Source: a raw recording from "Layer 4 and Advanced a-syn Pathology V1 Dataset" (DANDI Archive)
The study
Alpha-synuclein preformed fibrils, which seed Lewy-like aggregates, were injected into mouse primary visual cortex (V1). Neuronal calcium was then imaged in vivo to follow activity in layer 4 (Scnn1a-Cre:GCaMP8s mice, 3-6 months after injection) and at an advanced stage of pathology (Thy1-jRGECO1a mice).

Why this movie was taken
It is one of many runs, visual or spontaneous, from several mice and ages. This is a visual stimulation run at 5 months, labelled DG (read as drifting gratings); stimulus times are not stored. The file does not say whether this mouse got fibrils or was a control. Two-photon imaging shows GCaMP8s, targeted mainly to layer 4 excitatory neurons; it brightens when they fire and does not label aggregates. Left: fluorescence, fixed contrast. Right: dF/F in the same field, against each pixel's 30th percentile in this clip, 0% (black) to +106% (white); fine speckle is noise and embossed edges are tissue motion. The clip covers 59.6 s (raw frames 520-1119 of 1500, at 10 Hz); each of 150 frames averages 4 raw frames (0.4 s), so faster events are blurred. Frames were rigidly aligned (shifts up to 5 px) and smoothed; bleaching was not corrected. Scale not recorded; the picture may be rotated or mirrored.

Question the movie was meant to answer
Which labelled cells change brightness during the visual stimulation run, when, and how are any changes distributed across the field and among cells?

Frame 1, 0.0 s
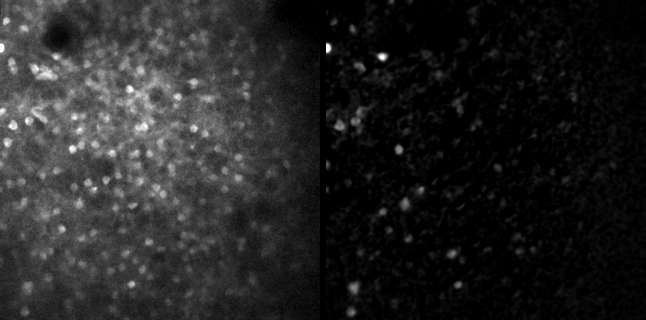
These are mostly layer 4 excitatory neurons of mouse primary visual cortex, which receive visual input from the thalamus and pass it mainly to layer 2/3. When one fires, calcium enters through voltage-gated channels, binds GCaMP8s and brightens the cell body; brightness falls as calcium is pumped out. Dozens of compact somata sit in a diffuse glow of dendrites, axons and out-of-focus cells, and the round dark gap is probably a blood vessel, which contains no indicator. In healthy V1, many neurons prefer particular grating orientations or directions, and in mice these preferences are largely intermixed, so each stimulus should recruit a scattered subset. Alpha-synuclein aggregates could disturb synaptic drive or excitability, but this animal's treatment is unknown and aggregates are invisible here.

At this moment activity is sparse. Perhaps a dozen or two somata stand above their own quiet level, most strongly one near the vessel and one at the field's edge, while most labelled cells, including many with bright resting fluorescence, stay near baseline. Resting brightness therefore mostly reflects expression and focus rather than firing. The neuropil is also quiet, arguing against a strong population-wide volley now. Whether the active cells are answering a grating or firing spontaneously cannot be told; the dim far side is too poorly lit or labelled to judge.

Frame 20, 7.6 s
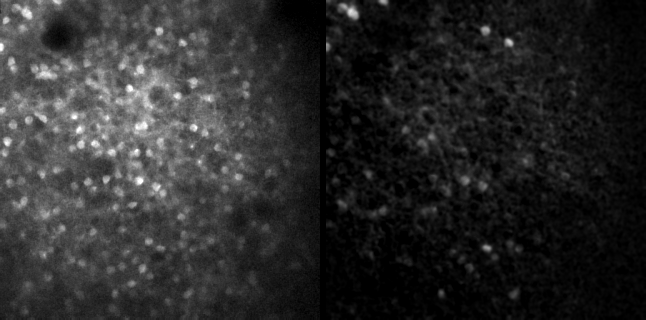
Layer 4 activity passes from one scattered set of neurons to another, with a lull between. The neuron beside the vessel stays bright for nearly three seconds, probably through repeated firing, since a GCaMP8s transient from a single spike usually fades faster, then returns close to baseline by 4.0 s. A neuron near the field's centre rises from 2.0 s, flares at 2.4 s and fades as calcium is cleared. From about 4.4 to 6.8 s few somata are active, mainly one near the vessel-side corner and one along the same edge. The whole field also dims by about 10% at 5.6–6.4 s, so this lull looks deeper than it is.

By 7.6 s more somata are active again: two neurons along that edge stand out, and the central neuron brightens a second time alongside a neighbour. The diffuse signal rises weakly across the field too, as it had briefly near 1.2 and 2.4 s. Neuropil carrying shared input, perhaps from a grating or a change in arousal, could do this, but silent somata brighten almost as much, so a focus or brightness change probably contributes. Scattered, changing membership fits intermixed tuning but does not establish it.

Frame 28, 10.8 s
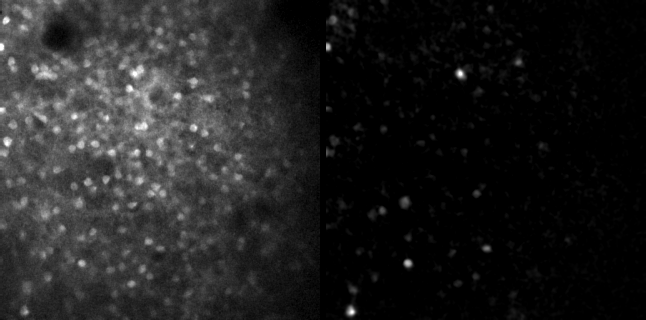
Layer 4 firing turns over among scattered neurons while the whole field briefly brightens and dims. The diffuse rise peaks near 8.0 s, when the edge pair, a corner neuron near the vessel and a neuron far from the vessel are bright and the central neuron is still active, then largely collapses by 8.8 s. Silent somata rise and fall by nearly the same 13–15% as the neuropil around them, so a focus or brightness change probably explains much of this swing. A neuron between the vessel-side edge and the centre is a clearer case of firing: it appears abruptly at 8.4 s, with what is probably a dendrite, peaks at 8.8 s and fades by 9.6 s as calcium is cleared. A second, weaker diffuse rise at 9.6 s comes with tissue motion; one cell close to the pair and one toward the edge opposite the vessel are active then.

By 10.8 s the neuropil is dark, yet the neuron opposite the vessel is still bright after over a second, probably from repeated spiking. A corner neuron has joined it since 10.0 s, and another between the vessel and the edge pair flares abruptly. Strong somatic calcium without a neuropil rise suggests selective drive or spontaneous firing rather than a shared volley. A changing grating could reshuffle membership this way, but without stimulus times that remains a guess.

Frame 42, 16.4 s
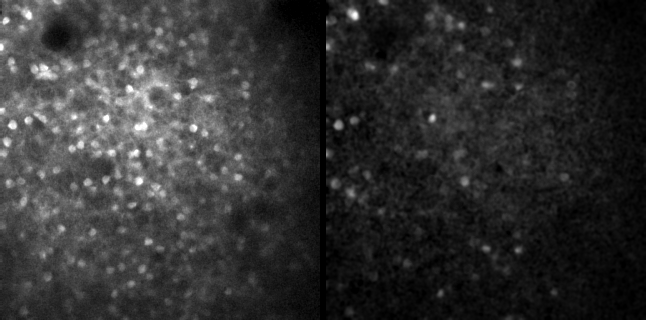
Layer 4 hands activity to a new scattered set of neurons, and the whole field then brightens without more neurons joining. The neuron opposite the vessel dims by 11.6 s. The corner neuron and the one flaring near the vessel decline over two to three seconds, slow enough to suggest tapering spiking rather than calcium clearance alone. A faint central neuropil rise at 12.8 s is gone by 13.6 s.

From 14.4 s other neurons build up. By 15.6 s one near the centre and one in the corner beyond the vessel are strongly active, along with two neighbours near the vessel-side edge, while neuropil remains low. At 16.4 s the field brightens by almost a fifth. The increase scales with resting brightness rather than adding a fixed amount, which argues against leaked screen light, but silent somata and even the dim interior of the vessel gain nearly the same fraction and the number of active somata does not change. A focus or field-wide brightness change is therefore likelier than a recruitment of the network, although diffuse neuropil input spreading into these regions as blur could add to it. Rises near 1–2, 8 and 16 s hint at a repeating stimulus, but three irregular episodes cannot establish one.

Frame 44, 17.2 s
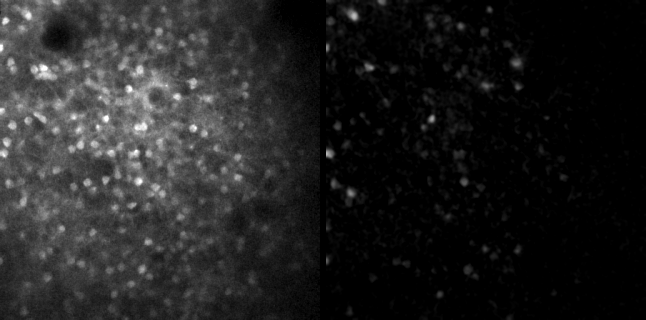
A scattered set of layer 4 neurons keeps firing while the field-wide brightening fades within 0.8 s. The neuropil darkens through 16.8 s and is almost silent by 17.2 s, apart from a faint patch around the central neuron; silent somata, the vessel interior and the poorly labelled side lose a similar fraction, so this is probably mainly a focus or brightness change. The central neuron, the corner neuron beyond the vessel and several cells between the centre and the far edge stay clearly above baseline, so ongoing spiking probably replenishes their calcium. The two neighbours near the vessel-side edge instead fade quickly, one to near baseline, as expected when firing stops and calcium is pumped out.

Membership is also turning over: another neuron on that edge brightens steadily, a cell in the bright cluster near the vessel peaks briefly at 16.8 s, and a weak soma appears far from the vessel. Neighbours diverging this way favours cell-specific drive over a shared volley, and the number of active somata hardly changes as the field dims.

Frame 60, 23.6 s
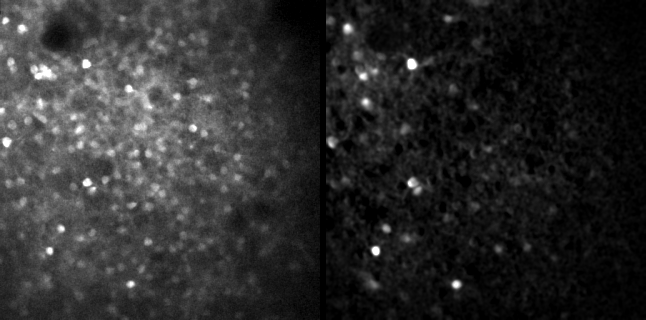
Layer 4 hands firing to a new scattered set of strongly active neurons. The apparent near-silence at 17.6–18.0 s is mostly a dip of about 15% in the brightness of the whole field: about ten somata stay above their surroundings through it. The central neuron fades slowly, still standing out at 19.2 s. By 20.4 s neurons at the corner, along the vessel-side edge and far from the vessel are active, and at 21.2 s a neuron in the cluster near the vessel flares strongly.

Recruitment is staggered: one neuron peaks around 21.6 s and dims as its neighbour takes over at 22.4 s, while the neuron far from the vessel stays bright for over three seconds, probably through repeated spiking. By 22.8 s a neuron near the vessel is intensely bright, with what is probably its dendrite faintly visible, and by 23.6 s an adjacent pair has risen.

The diffuse signal is also up by about 10%, with dark gaps that often coincide with labelled somata, probably silent cells amid active processes. Yet silent somata on average brighten as much as their surroundings, so shared input and a brightness or focus change cannot be separated, and motion adds texture at 21.6 s. The spacing of 7–8 s resembles that of the earlier rises, but the 20.4 s rise does not fit a regular stimulus.

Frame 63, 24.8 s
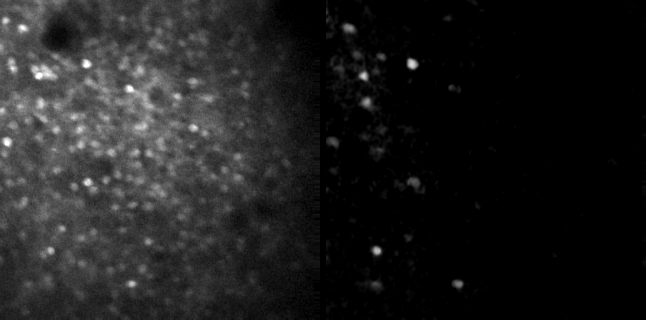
Layer 4's active set mostly persists before weakening, with little new strong recruitment. The neuron near the vessel, two in the cluster region beside it and two on the side away from the vessel stay above baseline throughout. Over a second of elevated calcium probably means continued spiking. At 24.0 s a few moderate cells brighten, including one between the vessel and the centre, and another close to the cluster rises while its neighbour fades, so drive still differs between adjacent cells. The adjacent pair dims sharply by 24.8 s, its smaller member almost disappearing, as expected if firing stops and calcium is pumped out.

The neuropil falls to nearly nothing except weakly near the vessel-side edge. However, somata smear sideways from 24.4 s and even the dim, poorly labelled side darkens, so brain movement, perhaps with a focus shift, probably accounts for part of this loss. The collapse is therefore weak evidence that shared input has ended, and I would now hold the repeating-stimulus timing more loosely.

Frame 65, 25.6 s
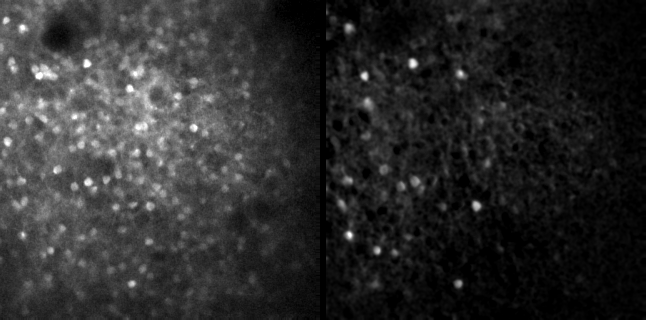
Layer 4 is recruited again, with new neurons joining cells that have kept firing. The neuron near the vessel and its companions by the cluster stay bright, as do two on the side away from the vessel, so their spiking probably continues. By 25.6 s a neuron between the vessel and the centre, one below the centre and one low along the vessel-side edge stand out sharply, the last two having been faint or absent at 25.2 s. A loose group between them rises moderately, while a weak edge cell and another far below the vessel fade.

The neuropil returns weakly at 25.2 s and strengthens by 25.6 s, outlining many dark, soma-sized gaps that are probably silent cells. Together with the new somata, this favours shared input reaching a selective subset. However, the tissue also sharpens after the earlier smear, so restored focus could contribute, including to the rise on the dim side. The 23.6 s episode may thus have continued through the movement rather than ended, so this return need not mark a new stimulus.

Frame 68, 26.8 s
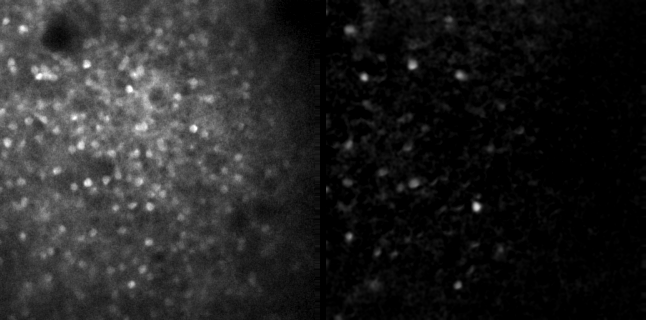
Layer 4 is winding down from broad recruitment to a few persistently active neurons. The neuron below the centre peaks at 26.0 s and is still bright at 26.8 s, probably through continued spiking. The neuron near the vessel, one in the adjacent cluster and one between the vessel and the centre dim only gradually. In contrast, the low edge neuron holds until 26.0 s and then falls steeply, and one of the two active cells on the side away from the vessel nearly vanishes by 26.4 s, as expected when spiking stops and calcium is cleared. The loose group between them fades in step, with almost no strong new recruits.

The neuropil ebbs over the same second and is nearly gone by 26.8 s. The parallel but uneven decline of somata favours waning shared input, with some cells still driven. However, motion streaks return and the dim side darkens too, so a focus shift probably exaggerates the final drop.

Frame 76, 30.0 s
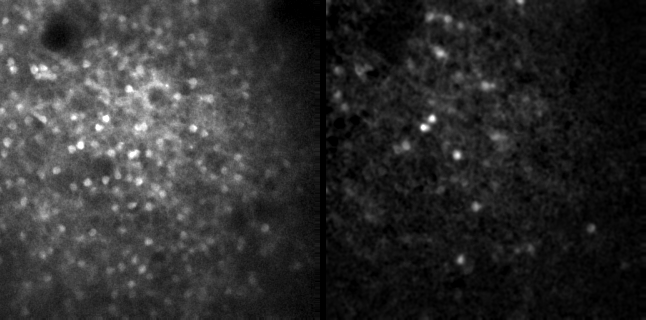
Layer 4 hands activity from the previous set of neurons to a new one, which then keeps firing. The neurons near the vessel, in the cluster and between vessel and centre fade to faint by 28.0 s. Meanwhile a row of three cells between vessel and centre takes over in sequence: the lowest peaks at 28.0–28.4 s and is weak by 29.6 s, the middle one stays bright throughout, and the uppermost climbs slowly to match it. Such different time courses in near neighbours favour cell-specific drive, probably from different tuning or adaptation.

Other cells join at their own times: one above the row by 28.4 s, one near the centre abruptly at 28.8 s, and two scattered ones by 30.0 s. The neuron below the centre dims but remains active after four seconds, probably through continued spiking.

The neuropil rises only weakly, with dark soma-sized gaps, so shared input looks modest. Strong recruitment beginning near 28 s, only a few seconds after the previous episode, further weakens my 7–8 s repeating-stimulus guess.

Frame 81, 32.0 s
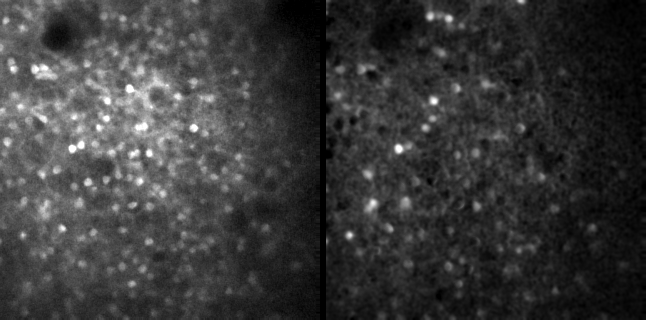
Layer 4 replaces one active set with another while the whole field slowly brightens. The two row neurons bright at 30.0 s hold until 31.2 s and fade markedly by 32.0 s, as expected if sustained spiking tapers, through adaptation or loss of drive. A neuron just above them rises between 30.4 and 31.2 s and stays bright, while one below climbs more slowly and is strongly active by 31.6–32.0 s as its immediate neighbour stays weak. Recruitment on both sides argues against a wave travelling along the row; cell-specific drive fits better.

The neuron near the centre declines, while a pair in the field beyond the vessel strengthens, and several cells low on the vessel-side half emerge from 31.2 s. The diffuse signal is low at 30.8 s, then rises about 15% through 32.0 s around dark, soma-sized gaps. Silent somata and the poorly labelled side rise about as much, and the number of active somata does not grow, so a focus or brightness change probably contributes heavily. The vessel interior gains only about half as much, which leaves room for some real neuropil input. The turnover starts before this rise, so shared input alone probably does not trigger it.

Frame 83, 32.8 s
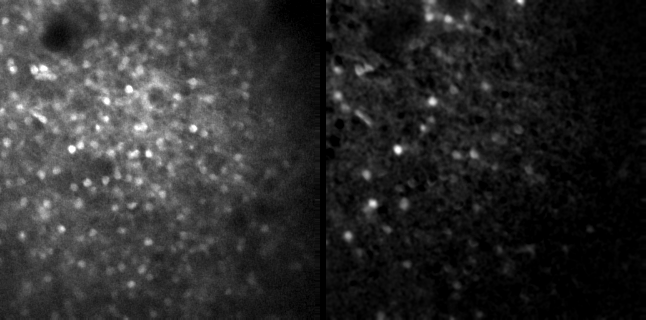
A few strongly driven layer 4 neurons keep firing while the field-wide brightening fades. The diffuse signal falls about 10% by 32.8 s, roughly halving its rise, but it is not gone. The neuron below the row, the one above it and two low on the vessel-side half stay bright, probably because continued spiking replenishes their calcium.

The faint neighbour of the neuron below the row disappears, a moderate cell below the centre fades and several weak cells far from the vessel dim, as expected if they stop firing and clear calcium. In contrast, two adjacent cells near the centre hold or strengthen slightly, so drive remains cell-specific.

The vessel interior keeps its brightness while the tissue dims, unlike the earlier field-wide swings, so part of this fall may be real neuropil activity ending. Silent somata and the poorly labelled side darken too, and somata near the vessel smear by 32.8 s. Movement or a focus shift therefore probably adds to the loss, and the pair beyond the vessel cannot be judged cleanly.

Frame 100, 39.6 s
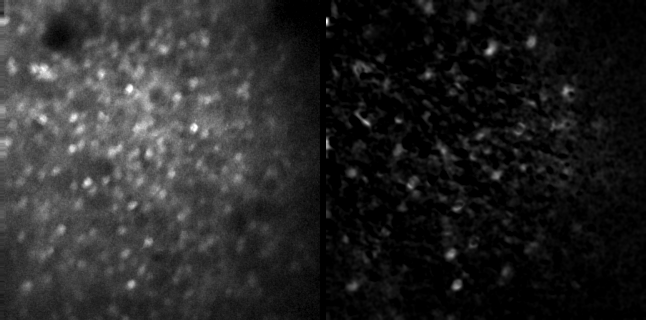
Layer 4 activity passes through several small sets of neurons while movement repeatedly disturbs the tissue. At 34.0 s the neuron below the row shares activity with its immediate neighbour, which had been nearly silent, against low neuropil; both are weak by 35.2 s. By then a neuron at the vessel's border and one toward the adjacent edge are rising. Both are intensely bright at 36.0 s, when the diffuse signal lifts around dark, soma-sized gaps and a cell on the side away from the vessel joins. The number of active somata does not rise with that lift and silent somata brighten equally, so it is weak evidence of shared input.

Strong movement smears the tissue at 36.4 s and blurs it through 37.6 s, giving somata false dark and bright edges. Even so, by 37.2 s the border neuron has dropped sharply, while the edge neuron stays bright and a cluster cell and another nearby fire strongly. At 38.4 s others take over, and the neuron below the row is active again, so it can be re-recruited within seconds.

At 39.6 s movement smears the tissue again, so the apparent quiet cannot be read as silence, though a few compact somata remain bright.

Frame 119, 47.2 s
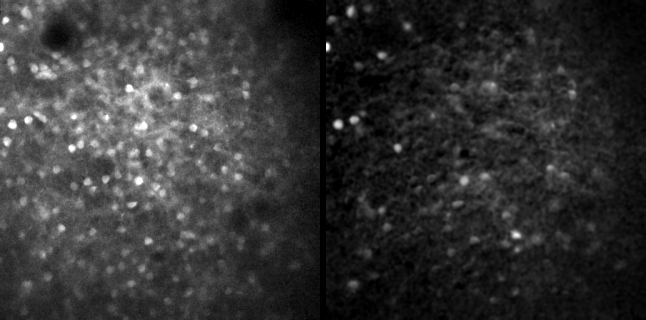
Layer 4 re-enters a firing pattern close to the one at the start of the clip. When the tissue sharpens at 40.8 s, many separate somata are moderately active, supporting caution about the apparent quiet at 39.6 s. At 41.6–42.4 s the whole field dims by about 15%, silent cells and the poorly labelled side included, while about as many somata as before stand above their surroundings, so this lull is mostly a brightness dip.

By 43.2 s a neuron near the vessel-side edge, one beside the vessel and one far from it are strongly active, and one at the very edge of the field joins by 44.0 s. The first neuron's immediate neighbour rises late to match it by 46.4–46.8 s, and a neuron below the centre flares from 46.0 s. These neurons fired in the same order at 0–2.4 s, about 44 s earlier, so they may be answering a repeated grating, or replaying a shared internal state.

By 47.2 s the diffuse signal is raised across much of the field, around at least one dark soma, and another neuron far from the vessel joins. Silent somata and the poorly labelled side brighten equally and fewer somata are active than a second before, so a focus or brightness change probably explains much of this rise.

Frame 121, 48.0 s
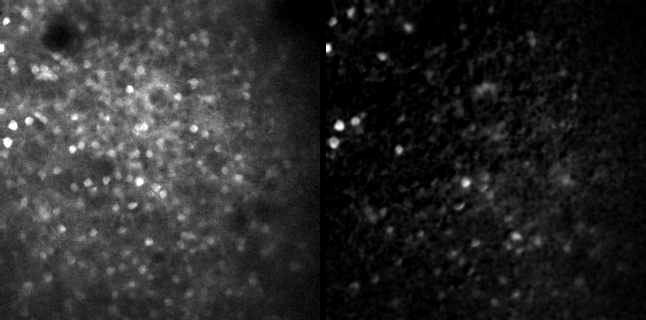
A few layer 4 neurons keep firing and one joins abruptly while the field-wide brightening eases. The diffuse signal darkens first on the vessel side, at 47.6 s, and more widely by 48.0 s, leaving a patch near the centre that is probably active processes or an out-of-focus cell. The field as a whole falls less than 10%, silent somata by as much as their surroundings, so this is weak evidence that shared input has ended.

The edge neuron and the one below the centre stay bright, probably through continued spiking. The edge neuron's neighbour dips at 47.6 s and partly recovers, a flicker too small to separate from motion. A third cell beside this pair is faint at 47.6 s but intense by 48.0 s, consistent with a new burst that needs no neuropil rise. In contrast, the neuron far from the vessel dims slightly, as does the companion of the one below the centre, as expected if spiking tapers.

Motion streaks and dim-side darkening mean a focus shift may contribute, so the uneven order of the neuropil loss is weak evidence of spatially ordered input.

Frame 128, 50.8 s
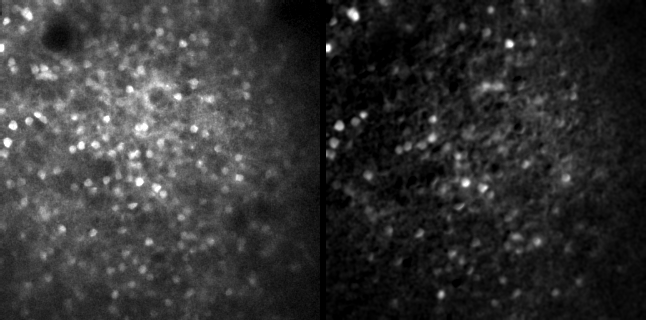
Layer 4 shifts activity from the vessel-side edge group toward a new scattered set nearer the centre. Two members of that edge trio fade markedly by 49.6 s, as expected if spiking tapers and calcium is cleared, while the third declines less and a small neighbour rises. The neuron below the centre dips at 48.8 s just as its companion strengthens; both are active from 49.6 s, so adjacent cells are probably driven separately.

One neuron toward the edge opposite the vessel's side emerges by 48.8 s and is intense by 50.4 s. By then the corner neuron near the vessel is stronger, and a loose chain between the edge group and the centre has joined. The diffuse central patch also sharpens into an elongated group of bright spots, probably adjacent somata or a process.

Neuropil recovers weakly by 48.8 s, so the 48.0 s loss was only a brief dip. It falls again amid motion streaks at 49.6–50.0 s, then partly returns, making its link to shared input uncertain.

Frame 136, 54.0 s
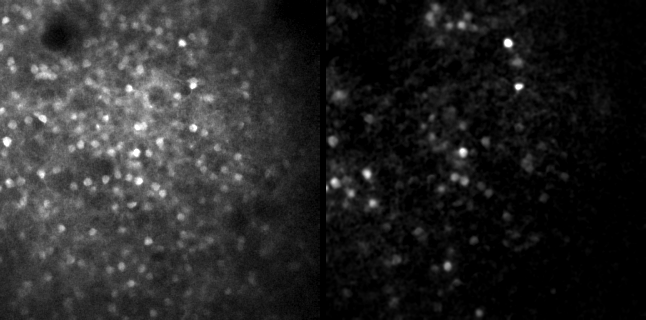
Layer 4 activity peaks around the centre, then passes to another scattered set, while one cell keeps firing throughout. At 51.2–51.6 s about twenty somata are active, many clustered near the neuron below the centre, as the whole field brightens. The corner neuron and the intense neuron on the side away from the vessel fire together here as they did near 8 s, continuing the 44 s repeat, but the cells that now join are different. At 52.0 s the tissue shifts and many of these somata dim at once, so movement exaggerates the drop. The edge group, corner neuron and the neuron below the centre fade over the next second or two, as expected if spiking tapers. The intense neuron stays bright to 54.0 s, probably through sustained spiking.

Recruitment is staggered: a neuron far from the vessel strengthens through 52.8 s as two near the vessel-side edge begin rising. By 53.6 s these two are stronger, one neuron near the centre flares, and another fires below the persistent cell, with a thin extension that is probably its dendrite. A loose group near the vessel joins too. Active somata then increase while the diffuse signal falls by 54.0 s, which favours selective drive. The elongated central patch becomes an arc around a dark gap at 52.0 s, so motion at that rim may explain it better than adjacent somata.

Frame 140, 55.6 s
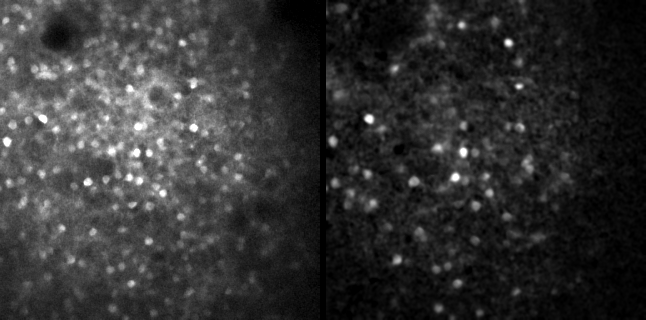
Layer 4 keeps about the same number of active neurons but swaps some of them, as the whole field brightens. A neuron near the vessel-side edge climbs steadily to intense by 55.6 s, one below and toward that edge emerges as a ring by 55.2 s (cytoplasmic GCaMP around a darker nucleus), and others join near the vessel and far from it. Meanwhile part of the vessel-side edge group and the neuron below the persistent cell decline, as expected if spiking tapers. The central neuron stays bright, probably through repeated spiking.

Drive still differs between neighbours: in a touching pair below the central neuron, one strengthens as the other weakens. A dark gap on the vessel side of the centre is a labelled neuron that had been active earlier and now sits below its own baseline, so it is probably silent.

The diffuse signal rises about 10% from 54.0 s. Silent somata and the poorly labelled side rise equally, so a focus or brightness change is at least as likely as shared input, although new somata do appear alongside it.

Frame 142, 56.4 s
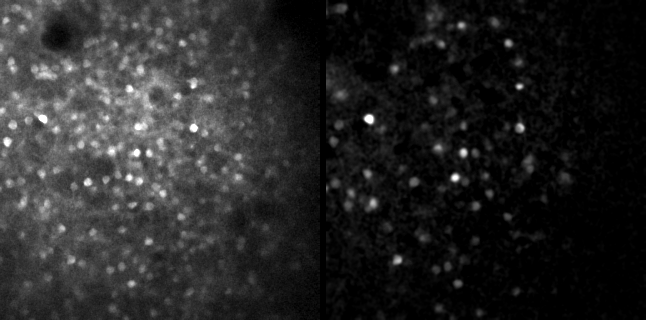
Layer 4's most strongly driven neurons keep firing as the whole field dims. The diffuse signal eases slightly by 56.0 s, then falls sharply by 56.4 s. The intense neuron near the vessel-side edge, the central neuron and the brighter cell of the pair below it stay well above baseline, so repeated spiking probably keeps replenishing their calcium.

Membership still shifts cell by cell. A neuron between the centre and the side away from the vessel strengthens by 56.0 s and holds, while its immediate neighbour fades. The long-persistent neuron on that side finally declines in steps, as does a cell at the vessel-side edge, consistent with tapering spiking and calcium clearance. The opposite changes in the touching neighbours favour separate drive.

The number of somata standing above their surroundings stays near 25 throughout, while silent somata and the poorly labelled side darken by the same tenth as the neuropil. The sudden drop is therefore probably mostly a focus or brightness change rather than waning input to the network.

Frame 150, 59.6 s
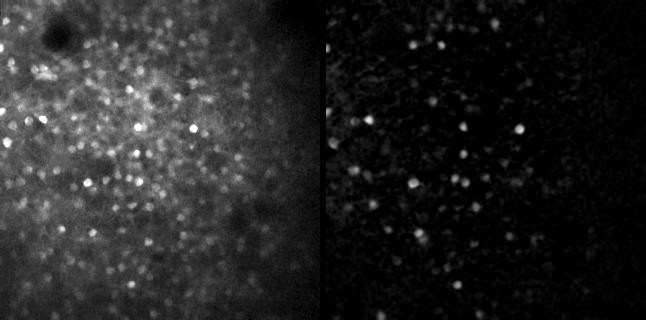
Layer 4 ends the clip with scattered neurons still handing over activity and more of them active than at the start: roughly two dozen of about two hundred measured somata stand above their surroundings, against about fourteen at 0.0 s. The central neuron peaks at 56.8–57.6 s and weakens by 59.2 s. A pair near the vessel strengthens by 57.6 s and dims by 59.6 s, and the intense neuron near the vessel-side edge is still strong, weakening only slightly at the end, consistent with tapering spiking.

Others climb meanwhile: one on the side away from the vessel becomes intense by 58.8 s, as does a cell just above the central neuron, and a ring-shaped one toward the vessel-side edge rises more moderately. In the touching pair, the brighter cell falls as its partner recovers to match it, again favouring separate drive.

The diffuse signal returns at 56.8 s, so the 56.4 s collapse was only a dip. It is nearly gone at 58.0 s and flickers again at 59.2 s with motion streaks and dim-side brightening, so these fast swings are probably largely optical. Somatic turnover is the firmer evidence, but without stimulus times it cannot be assigned to gratings.

